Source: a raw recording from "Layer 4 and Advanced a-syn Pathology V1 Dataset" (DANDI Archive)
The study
Alpha-synuclein preformed fibrils, which seed Lewy-like aggregates, were injected into mouse primary visual cortex (V1), and neuronal calcium was imaged there in vivo: layer 4 in Scnn1a-Cre:GCaMP8s mice at 3-6 months after injection, and Thy1-jRGECO1a mice at a later stage.

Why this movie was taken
It is one of many raw runs, collected to follow V1 activity over months; it was not chosen for what it shows. It is a spontaneous activity run in a live Scnn1a-Cre:GCaMP8s mouse, 5 months after injection. The file does not say whether this mouse got fibrils or was a control. Two-photon imaging of GCaMP8s, targeted mainly to layer 4 excitatory neurons; it brightens when they fire and does not label aggregates. Left: fluorescence, fixed contrast, gamma 0.8. Right: same field, dF/F against each pixel's 30th percentile in this clip, 0% (black) to +129% (white); fine speckle is noise, embossed edges are tissue motion. The clip is 59.6 s (150 frames, about 0.4 s apart) from a 3000-frame run at 10 Hz; 4 raw frames are averaged per frame, so fast events are blurred. Frames were rigidly aligned and smoothed; bleaching was not corrected. Scale not recorded; orientation may be rotated or mirrored.

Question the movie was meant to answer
Which neurons in this field change in calcium signal without a described stimulus, when, how often, and are any changes shared between cells?

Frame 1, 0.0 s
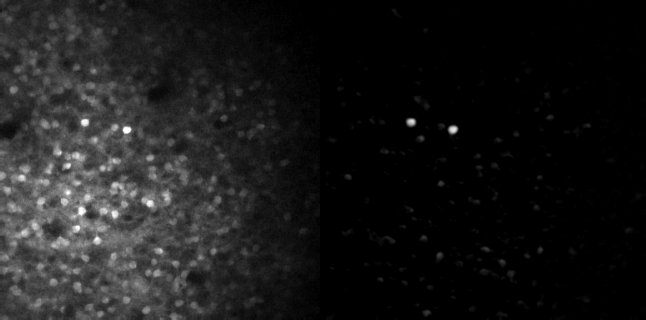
The cells here are mainly layer 4 excitatory neurons of mouse visual cortex, packed as small round somata in a haze of labelled neurites, with dark gaps that are probably blood vessels. In other work, these neurons receive visual thalamic input, excite one another and drive the layers above, while local inhibition keeps their firing sparse. When one spikes, voltage-gated channels admit calcium, which binds GCaMP8s and brightens it; pumps and buffers then clear the calcium, so the signal outlasts the spikes. With no described stimulus, activity would reflect thalamic drive, recurrent input and behavioural state. Seeded alpha-synuclein could disturb that balance through synapses, but this mouse's treatment is unknown and aggregates are unlabelled.

At this moment the network is mostly quiet, with two active cells standing out: a pair of nearby somata, separated by a few cell widths, are far above their own baselines, consistent with recent spike bursts. Several other somata are only weakly raised, which could be a few spikes or decaying calcium, while thin crescents more likely reflect tissue motion. Many somata bright in raw fluorescence barely register in dF/F, so their brightness probably reflects indicator level or steady resting calcium rather than a new event. The pair may share input or coincide by chance; only repeated co-activation would distinguish these.

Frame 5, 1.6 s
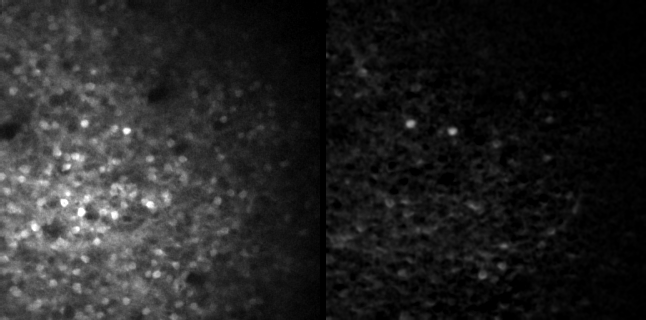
The labelled network goes from near silence to a shallow, field-wide rise. Over the first 0.8 s the weakly raised somata fade together, as expected if calcium were clearing, although tissue settling could contribute. By 1.2 s faint patches return, and by 1.6 s the haze between somata is raised across much of the densely labelled region, leaving many cell bodies as dark holes. The signal is therefore mostly in neuropil, probably dendrites and local axons of layer 4 cells receiving shared input below or near spike threshold. A few somata rise modestly too, perhaps with spikes. In other work, arousal or movement produces such broad activation, but behaviour is not shown. The cells stay in register and about as sharp as just before, so a focus change is unlikely to be the main cause, though light from tissue above and below the plane adds to the haze.

The active pair dims only partly and roughly in parallel. That is slow for GCaMP8s after isolated spikes, so both cells probably keep firing or are clearing a large calcium load.

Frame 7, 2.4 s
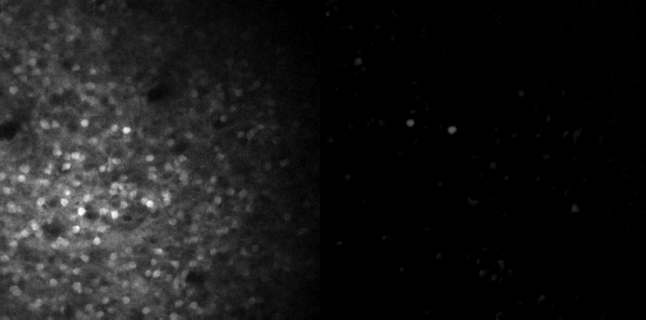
The broad activation ends within about 0.8 s, leaving the network close to silent again. The neuropil haze breaks into patches by 2.0 s and by 2.4 s sits at or below its own baseline almost everywhere, so the shared input to layer 4 dendrites and axons was probably brief. Thin processes have a high surface-to-volume ratio, so pumps can clear a small calcium load quickly. A rise and fall this uniform, with the tissue still shifting, could also partly be a focus change.

A loose cluster of somata away from the pair is modestly raised at 2.0 s and mostly faded by 2.4 s. A few spikes riding on the shared input could do this, though edge-like shapes make motion hard to exclude.

The original pair outlasts the haze, so its signal is not simply that wave. Both cells keep dimming, but one now falls further than its partner, suggesting that firing or calcium clearance differs between them.

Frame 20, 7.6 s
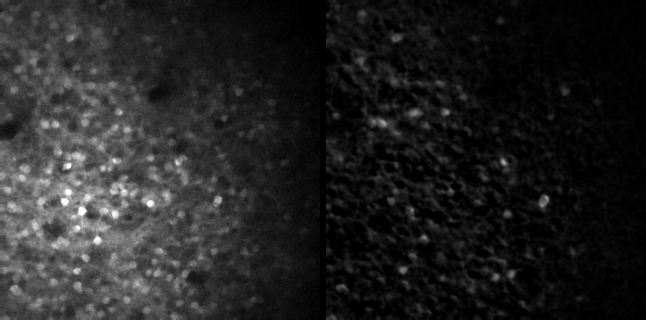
The network hands over from the original pair to a different, more scattered set of neurons, then ends in another field-wide rise. One member of the pair has almost returned to baseline by 3.2 s; its partner lags and is only faint by 4.8 s. That staggered decline suggests the partner fired longer or clears calcium more slowly, and argues against tightly shared firing as they decay.

From about 4 s, other somata rise, including several beside the pair, and many stay raised or strengthen through 6.8 s. This gradual build-up fits repeated spiking under growing common drive, although slow focal drift could also bring cells into view. The clearest newcomer, at the sparsely labelled margin, is weak at 6.0 s and strong by 7.6 s. Its ring shape fits cytosolic GCaMP8s surrounding a dimmer nucleus.

Neuropil joins broadly by 6.8–7.6 s, perhaps through a change in arousal or movement. However, embossed edges at 7.6 s show tissue displacement, so not all of that final rise can be read as calcium.

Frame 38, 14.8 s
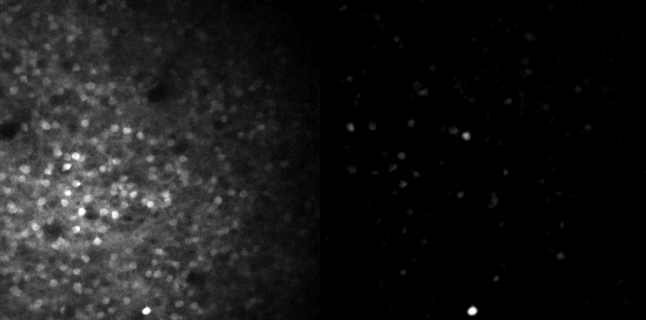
Layer 4 passes through a run of broad rises rather than one steady state, then drops back to sparse firing. Neuropil stays raised to 8.8 s after the embossing eases, falls to baseline by 9.6 s, then rises again from 10.0 s. At 10.8 s every cell smears into a streak: the tissue moves fast, probably because the animal moved, and the haze at 10.8–11.6 s is partly blur. The rise at 12.8 s is safer, since it is at least as strong with somata back in focus, and it ends by 14.4 s.

Within these rises, different neurons take turns. The ringed margin cell fades by 9.6 s; other somata peak at 8.0, near 10.4 and at 12.0 s. One member of the starting pair bursts at 12.4 s while its partner barely rises, so they are not locked together. These staggered peaks suggest that shared input biases the network while each cell's own synaptic input sets its spike timing.

At 13.2 s a soma at the field edge jumps from near baseline to intense within 0.4 s, as another soma far away also becomes strong. Both are still active at 14.8 s with the haze gone, so they outlast the broad drive.

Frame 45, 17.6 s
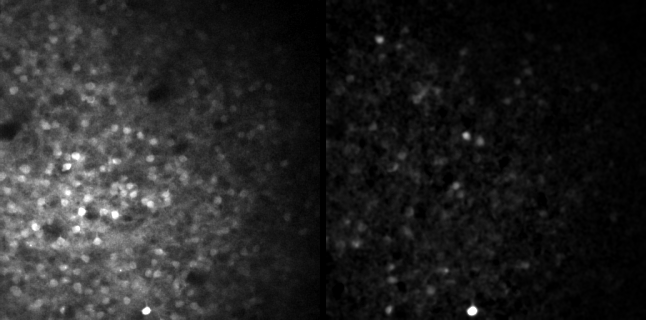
Layer 4 dips at 15.2 s to its quietest level since about 2.8 s, then recruits a few neurons before a new field-wide rise. At 15.6 s two touching somata brighten while the neuropil is still mostly dark. One is stronger at first, but the other overtakes it by 16.0 s and outlasts it, so they probably share input yet spike on different schedules. Beside a soma that was already active, a neighbour rises faintly at 15.6 s, is strong by 16.0 s and then fades; its companion stays brighter throughout.

From 16.0 s the haze returns and more scattered somata join by 16.8 s. Its grainy, embossed texture points to some tissue motion, but at 17.6 s the haze is smoother and stronger with cells still sharp and in register, which fits genuine neuropil calcium better than a focus change.

The edge soma has stayed near the display ceiling for about 4 s, through both quiet and broad phases. Continued firing is likely, though slow calcium clearance is possible, and clipping could hide a partial decline.

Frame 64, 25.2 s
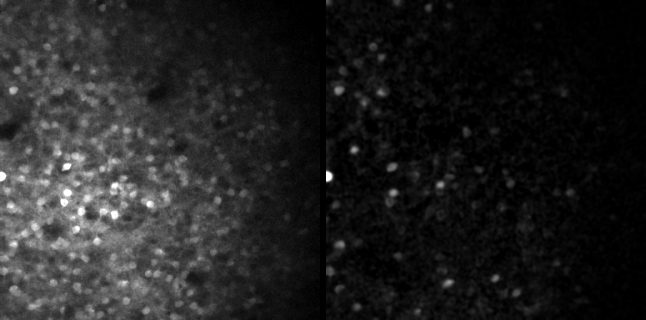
Layer 4 moves from one broad rise through a lull into another, with a new set of neurons active. The haze is gone by 18.4–18.8 s, then builds from 21.2 s to a peak at 22.4 s that matches the strongest earlier rises. Cells stay sharp there, so much of it is probably neuropil calcium. The long-active edge soma finally fades, falling to about half by 20.8–21.2 s and nearly to baseline by 24.0–25.2 s, so its firing probably stopped or slowed and pumps cleared its calcium.

Other cells take over in sequence. One soma is strong from 18.8 to 22.8 s, then weakens. Three others climb at 21.2–21.6 s, though one was already partly raised, and peak at 22.4–22.8 s, together with the haze; one peak is especially sharp. Their timing suggests that the same drive that raised the neuropil also pushed these cells to fire, although one episode cannot exclude chance. All are dimmer by 25.2 s.

By 24.0–24.4 s a small group elsewhere has brightened, and a soma cut by a different edge of the field climbs from 22.8 s to the display ceiling at 24.4 s. It stays there as the trio declines, so its burst was probably driven separately.

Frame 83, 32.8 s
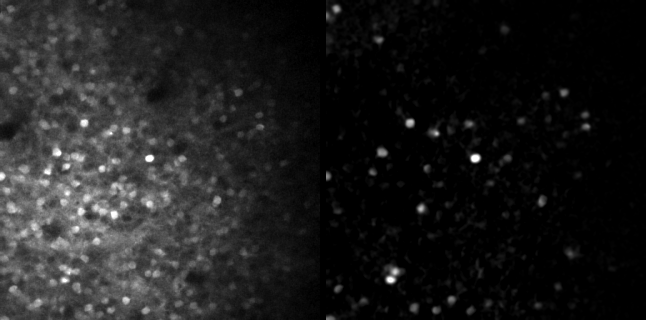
Layer 4 replaces one set of active neurons with another around a broad rise. One member of the preceding trio, dimmed at 25.2 s, leaps back to near the ceiling at 25.6 s. It stays strong to about 29.2 s, then decays to little by 32.8 s, as expected for a second, longer burst followed by calcium clearance. The clipped soma at the field edge holds near the ceiling until about 29.6 s, then fades too.

The haze peaks at 28.4 s with cells softened, so motion or defocus contributes; it is mostly gone by 30.4 s. Just after that peak, at 29.2 s, at least four scattered somata light up within one 0.4 s frame. By 30.4 s two very bright ones have followed, rising in step although far apart, and the margin cell has fired again. Such tight timing suggests that the broad drive recruited a subset. The cells then separate: the two brightest stay near the ceiling, others fade within a second or two, and a neighbour touching one bright cell becomes strong only at 31.2–31.6 s. One member of the starting pair also climbs from 29.2 s without its partner.

By 32.8 s neuropil is quiet while these somata persist, so strong firing is confined to few cells. A row along one border rises together at 31.2–31.6 s, which could be co-activation or a local focus change.

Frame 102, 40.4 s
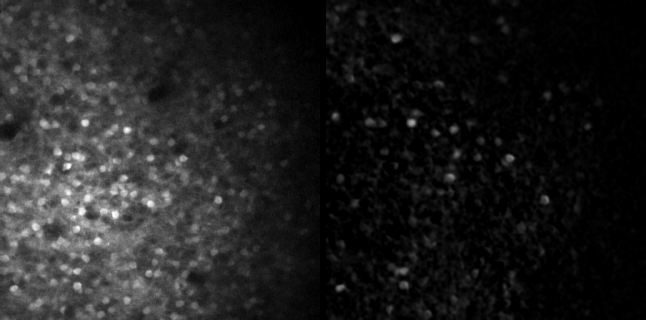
Layer 4 lets one active set decay, then recruits a smaller group of neurons on the falling edge of a brief broad rise. The brightest soma and the touching cluster stay strong to 34.0 s, where the late-joining neighbour is near its peak. By 35.2 s nearly all active somata dim together as neuropil falls too, suggesting withdrawal of shared drive; cells stay sharp, which makes a large focus shift less likely.

Haze returns at 36.0–36.8 s, partly embossed by motion. As it fades, the two cells that opened the clip burst again: both climb at 36.8 s, one having remained partly raised from its solo episode and the other rising from baseline. A soma near the brightest cell rises at 36.4–36.8 s too, and one beside the cluster at 36.4 s. These outlast the haze, which supports real spiking. The repeat strengthens the case that the starting pair shares an input or belongs to one ensemble.

Against dark neuropil both pair members peak near 38.8–39.2 s and then decline, one staying much brighter, so their amounts of firing or clearance differ. The formerly brightest cell keeps fading through 40.4 s, consistent with calcium clearance after its burst. Haze rises again at 39.6–40.0 s and is weakening by 40.4 s.

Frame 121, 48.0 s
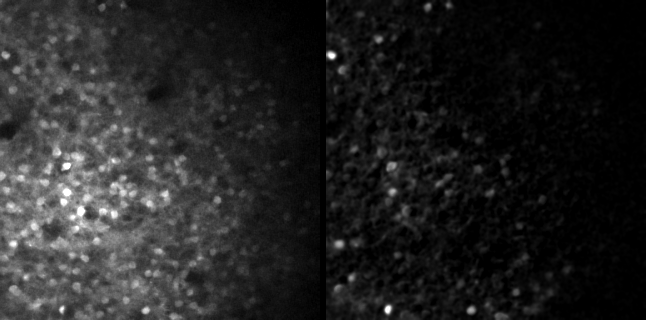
Layer 4 recruits a scattered set of neurons around one brief broad rise, falls nearly silent, then shifts to cells firing largely one after another. By 42.8 s two somata in one corner, a touching pair, the ringed margin cell and a central soma are strong as the haze rises to its peak at 43.2 s. Several were already climbing 1–2 s earlier, so shared input probably amplified ongoing firing rather than starting it.

At 44.0 s the neuropil is almost uniformly dark, yet the corner cells and central soma remain clear while the touching pair and margin cell have dropped sharply. That split argues against a pure focus change and suggests that some cells spiked longer. Faint strands around the central soma at 42.8 s, possibly active dendrites, have gone too.

Weaker haze then returns from 44.8 s. Two somata at one field edge reach the ceiling in turn, by 45.2 and 46.8 s. The second is the same edge cell that was active from 13.2 s to about 22 s, so it has a second, shorter burst, and by 48.0 s it has dimmed to about half while the first persists. Another soma elsewhere has become intense. These offset bursts point to cell-specific drive.

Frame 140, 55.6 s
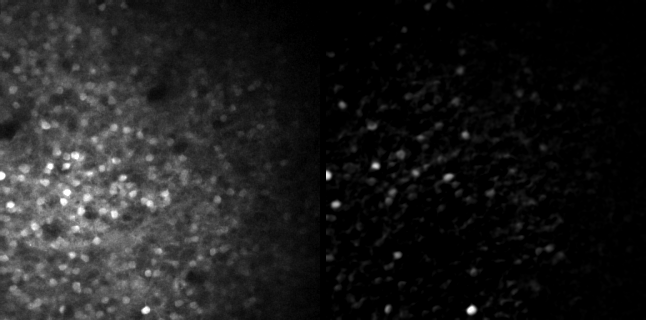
Layer 4 hands activity between small groups of neurons around broad rises at 50.8 and 51.6–52.0 s. In the centre, two touching somata burst in sequence: one reaches the ceiling at 49.2–50.0 s, while its neighbour, already raised at 48.0 s, peaks only at 50.8 s. By 52.0 s the first has fallen to about half while its partner is still intense, and both have faded by 54.8 s, so they probably share an input but spike on different schedules. The drop crosses blurred frames, so it is a poor measure of calcium clearance. Near one edge, two somata climb together at 49.2–50.0 s and stay strong past 54.4 s; one is the clipped cell that was bright from 24 to 30 s, now in a second burst.

The haze at 50.8 s comes with cells in focus and is probably neuropil calcium; from 51.6 to 52.8 s softened cells add defocus. With cells sharp again, three somata far apart rise in step from 53.2 s and all peak at 54.0 s, and a weaker fourth joins, so a common input probably drove this subset.

From 54.8 s the background darkens and most of these cells dim by 55.6 s. The long-active edge soma instead jumps at 54.4–54.8 s back to near the ceiling, its third burst of the clip.

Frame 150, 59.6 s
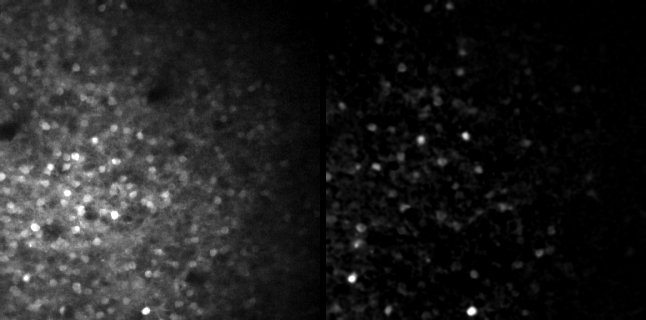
Layer 4 ends the clip with another modest broad rise that clears to reveal a scattered set of still-active neurons, followed by a weak return of haze. The rise at 56.0–56.8 s is grainy, so motion contributes, but its smoother, patchy form at 57.6 s may include neuropil calcium. By 58.4–58.8 s the neuropil is dark while many somata stay modestly raised, consistent with spiking or slower somatic clearance outlasting a shared input.

Individual cells still differ. Two somata at one edge and a central one fade from their earlier peaks. Another soma peaks at 56.8 s, sags until 58.8 s and partly recovers, perhaps by firing again. A cell near one corner, nearly silent at 55.6 s, climbs from about 56.8 s to the ceiling at 59.6 s, through both dark and hazy phases, its third episode after those near 41.6 and 47.6 s. The edge soma stays near the ceiling throughout, probably still firing. The distant soma that was active beside it in time from 13.2 s is raised again too, from about 54.4 s, so these two have twice shared a long active period.

Over the minute, broad rises recur; most somatic bursts are staggered, but a few small sets fire together. Without known treatment, neither can be linked to alpha-synuclein.

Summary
Layer 4 excitatory neurons combine thalamic and recurrent input, and spiking admits calcium that GCaMP8s reports. Over this minute, somatic bursts lasting about one to ten seconds ran alongside recurring field-wide neuropil rises. A pair of somata was active at 0.0 s and decayed unequally by 4.8 s; both burst again from 36.8 s. Neuropil rose at 1.6 s, repeatedly between about 7 and 14 s with a dip at 9.6 s, and again near 17.6, 22.4, 28.4, 36.4, 43.2, 50.8–52 and 54.4 s, with near-quiet intervals such as 2.8, 15.2, 35.2, 44.0 and 58.4 s. Fast tissue motion or blur marked 10.8–11.6, 28.4 and 51.6–52.8 s, but the rises at 12.8, 22.4, 43.2 and 50.8 s came with cells in focus, so a real neuropil component is likely there. More somata tended to be active when the haze was high. Some outlasted it: one edge cell stayed strong from 13.2 s to about 22 s and fired again near 46.8 s and from 54.4 s. Probably, shared drive or behavioural state biased the network, while each cell's own input set its burst timing.

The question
Partly answered. Scattered somata clearly changed without a described stimulus. Of 179 that brightened strongly, roughly 100 crossed a low threshold more than once, although motion inflates that count. Clear repeaters include the starting pair (0 and 36.8–40 s; one member also alone at 12.4 s and from about 29 to 35 s), the margin cell (7.6, 30 and 42.4 s), the edge cell (three bursts) and a clipped cell at another edge (24–30 and 49.6–58 s). Most bursts were staggered, but co-activity varied more than when each cell's trace was shifted at random. Small sets rose within about 0.4 s of each other at 29.2, 36.8 and 53.2–54.0 s, on or after broad rises, and the trio of 21.6 s peaked with the haze at 22.4 s. The size of the field-wide swings is similar in two other recordings, one from this mouse and one from another, whose treatments are also not given. Spike rates, stable coupling and any alpha-synuclein effect cannot be determined.

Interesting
1. The starting pair fires together at 0.0 s and climbs together at 36.8 s; their traces correlate at about 0.79, above any time-shifted alignment within the minute (largest about 0.4). Yet one member also bursts twice without the other. They could share input or belong to one ensemble. Confidence is moderate with two shared episodes; test across the full run, after subtracting neuropil.

2. The edge cell and a soma about 20 cell widths away are both active for several seconds from 13.2 s and again from about 54–56 s (correlation 0.87, against at most 0.65 when shifted). The pair was picked after looking, and the edge cell's burst at 46.8 s was not shared. Likewise, the cells raised at 7.6 s resemble those at 42–43 s. Recurring ensembles or a returning focal plane could explain this. Confidence is low; test with ensemble detection, a static co-label to track depth, and repeated sessions.

3. Some somata stay intense for several seconds through dark neuropil, while others lose half their signal within one to two seconds. Sustained firing is likelier than uniformly slow clearance, but cells may differ in calcium buffering. Confidence is moderate that durations differ, low on cause; test with targeted electrical recording during imaging, then compare fibril-injected and control mice.

